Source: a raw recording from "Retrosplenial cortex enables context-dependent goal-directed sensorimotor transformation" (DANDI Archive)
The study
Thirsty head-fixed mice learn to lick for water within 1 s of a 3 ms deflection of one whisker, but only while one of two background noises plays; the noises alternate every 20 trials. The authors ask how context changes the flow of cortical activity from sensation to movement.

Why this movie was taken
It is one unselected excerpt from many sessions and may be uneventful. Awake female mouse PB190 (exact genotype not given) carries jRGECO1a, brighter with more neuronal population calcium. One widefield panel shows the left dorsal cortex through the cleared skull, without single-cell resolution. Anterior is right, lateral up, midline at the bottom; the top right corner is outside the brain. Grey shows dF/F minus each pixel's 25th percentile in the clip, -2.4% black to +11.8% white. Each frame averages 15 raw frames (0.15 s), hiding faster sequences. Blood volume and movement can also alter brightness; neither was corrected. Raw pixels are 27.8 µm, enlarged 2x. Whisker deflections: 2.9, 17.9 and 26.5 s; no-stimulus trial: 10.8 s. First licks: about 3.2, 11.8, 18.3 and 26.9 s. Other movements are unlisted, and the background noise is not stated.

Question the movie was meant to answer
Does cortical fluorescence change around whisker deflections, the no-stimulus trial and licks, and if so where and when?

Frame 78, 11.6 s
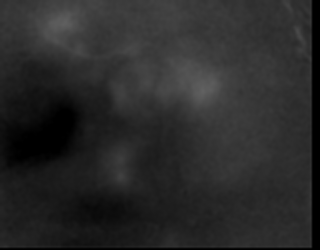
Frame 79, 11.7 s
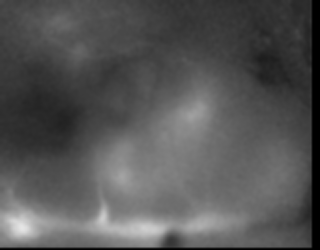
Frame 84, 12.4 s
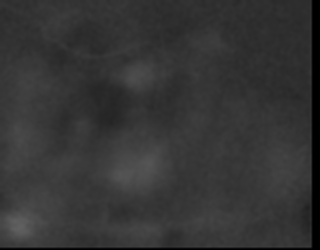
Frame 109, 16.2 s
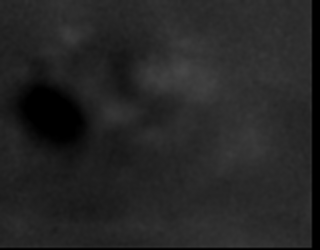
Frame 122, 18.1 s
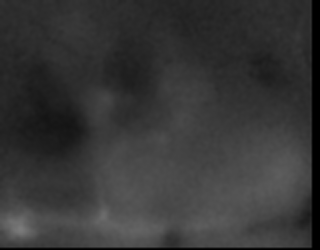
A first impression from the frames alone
Deep, smooth-edged local silences recur in one posterior territory in an awake, performing mouse. Seen: troughs below -2.4% form near the same place at 10.2-10.4, 10.9-11.6, 16.2-17.0 and 21.3-21.9 s, sometimes refilling and reforming within a few tenths of a second, with borders that do not follow vessels, while other cortex stays near baseline. Inference: the population may enter brief synchronous off-states, like local sleep or quiet-wake slow oscillations, between trials. Blood volume seems too slow for the fastest falls, but it and movement were not corrected. The repeated location suggests a preferred site and is not explained by the task.

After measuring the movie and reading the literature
Brief local dark patches in awake mouse cortex
In this awake mouse, patches of cortex up to 1.6 square millimetres, at the back and also over the tongue and jaw area, dim for a fraction of a second; such dips are more frequent in four calcium-reporting clips (two mice) than in two control clips (one mouse), but whether neurons fall silent was not tested.

What could not be tested comes first. Spiking, pupil, face and muscle tone, unbinned frames and a haemodynamic channel were unavailable, so 'off-state' and 'sleep' are untested. The one available state test was mostly negative: troughs were enriched when midline fluorescence was dim in 2 of 7 region-by-clip tests, both in mouse PB190 and uncorrected for multiple testing. That proxy is itself fluorescence.

The dark patches are real. A posterior region of up to 1.6 mm2 falls to the display floor around 10.2-10.9, 11.55, 16.2-16.95 and 21.3-21.75 s, and can refill and fall again within one or two 0.15-s frames. Flat cores are clipping, and depth is measured from the clip's 25th percentile.

The first description is too narrow in place. The tongue/jaw region also reaches the floor at 21.45-21.75 s; 18 of 40 local troughs are posterior and 17 anterolateral. Positive local events are as common, 37 against 40, so the dips are part of lively fluctuation. Three of 10 posterior runs end at a lick- or movement-like activation; seven do not.

Local troughs number 40, 35, 65 and 21 in four jRGECO1a clips (two mice), against 2 and 6 in two tdTomato clips (one mouse); one common floor gives 27, 20, 45, 19 against 2, 4. A posterior preference does not repeat as well: it is clear in 1 of 3 other calcium clips, and equal-floor posterior counts there are 0, 24 and 2. Extremes overlap too: the largest tdTomato interior fall, -4.4% per frame, exceeds those of two calcium clips (-3.7, -3.5), and one tdTomato posterior ROI falls faster than that of PB190 142. The count difference makes a mainly neuronal source likely (about 85%, inferred), but blood or movement stays at 10%.

The best single account, about 50% and inferred, is the low phase of local slow activity known from resting wakefulness, which the nearest paper I opened, PMC5401891, says may be locally restricted. Rivals are blurred 3-5 Hz visual bouts, whose published 5-Hz form was seen by voltage imaging, and plain gaps between local bursts. Complete off-states or local sleep get 5%: a lick follows one dip by about 0.3 s.

The passages I read of the source paper average trials or correlate pre-stimulus activity and do not mention such dips. Averaging to 0.15 s could blur a faster rhythm but should not create local patches; a 30-s excerpt cannot establish a preferred site. What is left as new is a single-clip calcium view of a known kind of fluctuation. The raw 100-Hz frames with the study's face and pupil traces would be the next test.

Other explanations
(a) Visual 3-5 Hz bouts, blurred and aliased by 0.15-s bins: 15%. For: posterior site, alternate-frame flips in PB176 842 f55-60, spontaneous 5-Hz bouts published. Against: dips of several frames, the anterolateral site, no peak.
(b) Ordinary fast local activity fluctuation without a special off-state, the dips being gaps between bursts: 15%. For: positive blobs as common as negative, and the weak state link. Against: large common falls below the 25th percentile with rapid reforming.
(c) Local sleep or complete off-states: 5%. For: calm moments and refilling. Against: a lick follows the 18.0-s dip by about 0.3 s; no evidence that spikes stop.
(d) Blood, movement or stray light as main cause: 10%. Against: far fewer local troughs in tdTomato, and mostly shared slow swings. For: extremes overlap. The largest interior local falls per frame are -3.0 and -4.4% in tdTomato against -3.7, -6.4, -6.7, -3.5% in calcium clips; the tdTomato 319 posterior ROI falls -2.43% in a frame, more than PB190 142 (-2.08%); and 6 of 7 weak (-1%) blobs in tdTomato 334 are posterior. One control mouse, no haemodynamic correction, motion check failed. The 10.2-s dip also follows a long posterior brightening (about 5.5-9 s), so an undershoot could add slowly to it.
(e) Unknown, for example inhibition around hippocampal ripples: 5%.

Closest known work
Nearest opened: PMC5401891. Its introduction states that slow waves, alternating silent and active phases of hundreds of milliseconds, occur in mouse cortex in resting wakefulness and may be locally restricted. Same in outline; its own data are voltage imaging during recovery from anaesthesia. Left as new: only that area-sized dips of this kind can be seen in single jRGECO1a widefield clips from task sessions, with site differing between clips. 
Also opened: PMC10015011, more local wave patterns in wake voltage imaging, but wave types rather than recurrent dips; PMC12894671, spontaneous 5-Hz bouts in V1 and retrosplenial cortex, faster and by voltage; PMC9876570, hyperpolarisation around awake ripples, strongest in retrosplenial cortex, where it mentions awake down-states and evidence against them; PMC12632314, local OFF periods induced in awake mice. 
Seen only in search lists: PMC8018737, PMC4686423, PMC11136495, PMC9395246. Tried, not available: PMC3085007, PMC5444194, PMC8815448, so local sleep in awake rats and 3-5 Hz V1 papers stay leads.

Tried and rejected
Display floor as sole cause: rejected, since re-clipping all movies to one floor keeps 19-45 blobs in 4 calcium clips against 2 and 4 in controls. Single posterior territory: rejected (18 against 17 blobs). General link to quiet: not supported (2 of 7 tests). Lick as what ends a dip: not supported (3 of 10 runs). Narrow rhythm: no peak, but sampling limits the test. Motion: corner registration unreliable (correlations -0.17 to 0.71, one impossible 45-px shift), counts neither way. First mask included the flickering skull edge; the counts use a stricter interior mask.
Data handling: 0.15-s averaging blurs and aliases fast rhythms but should not create local area-sized dips; percentile subtraction sets the zero and clipping makes the flat black cores; a 30-s excerpt cannot give rates or show that a site is preferred over a session.

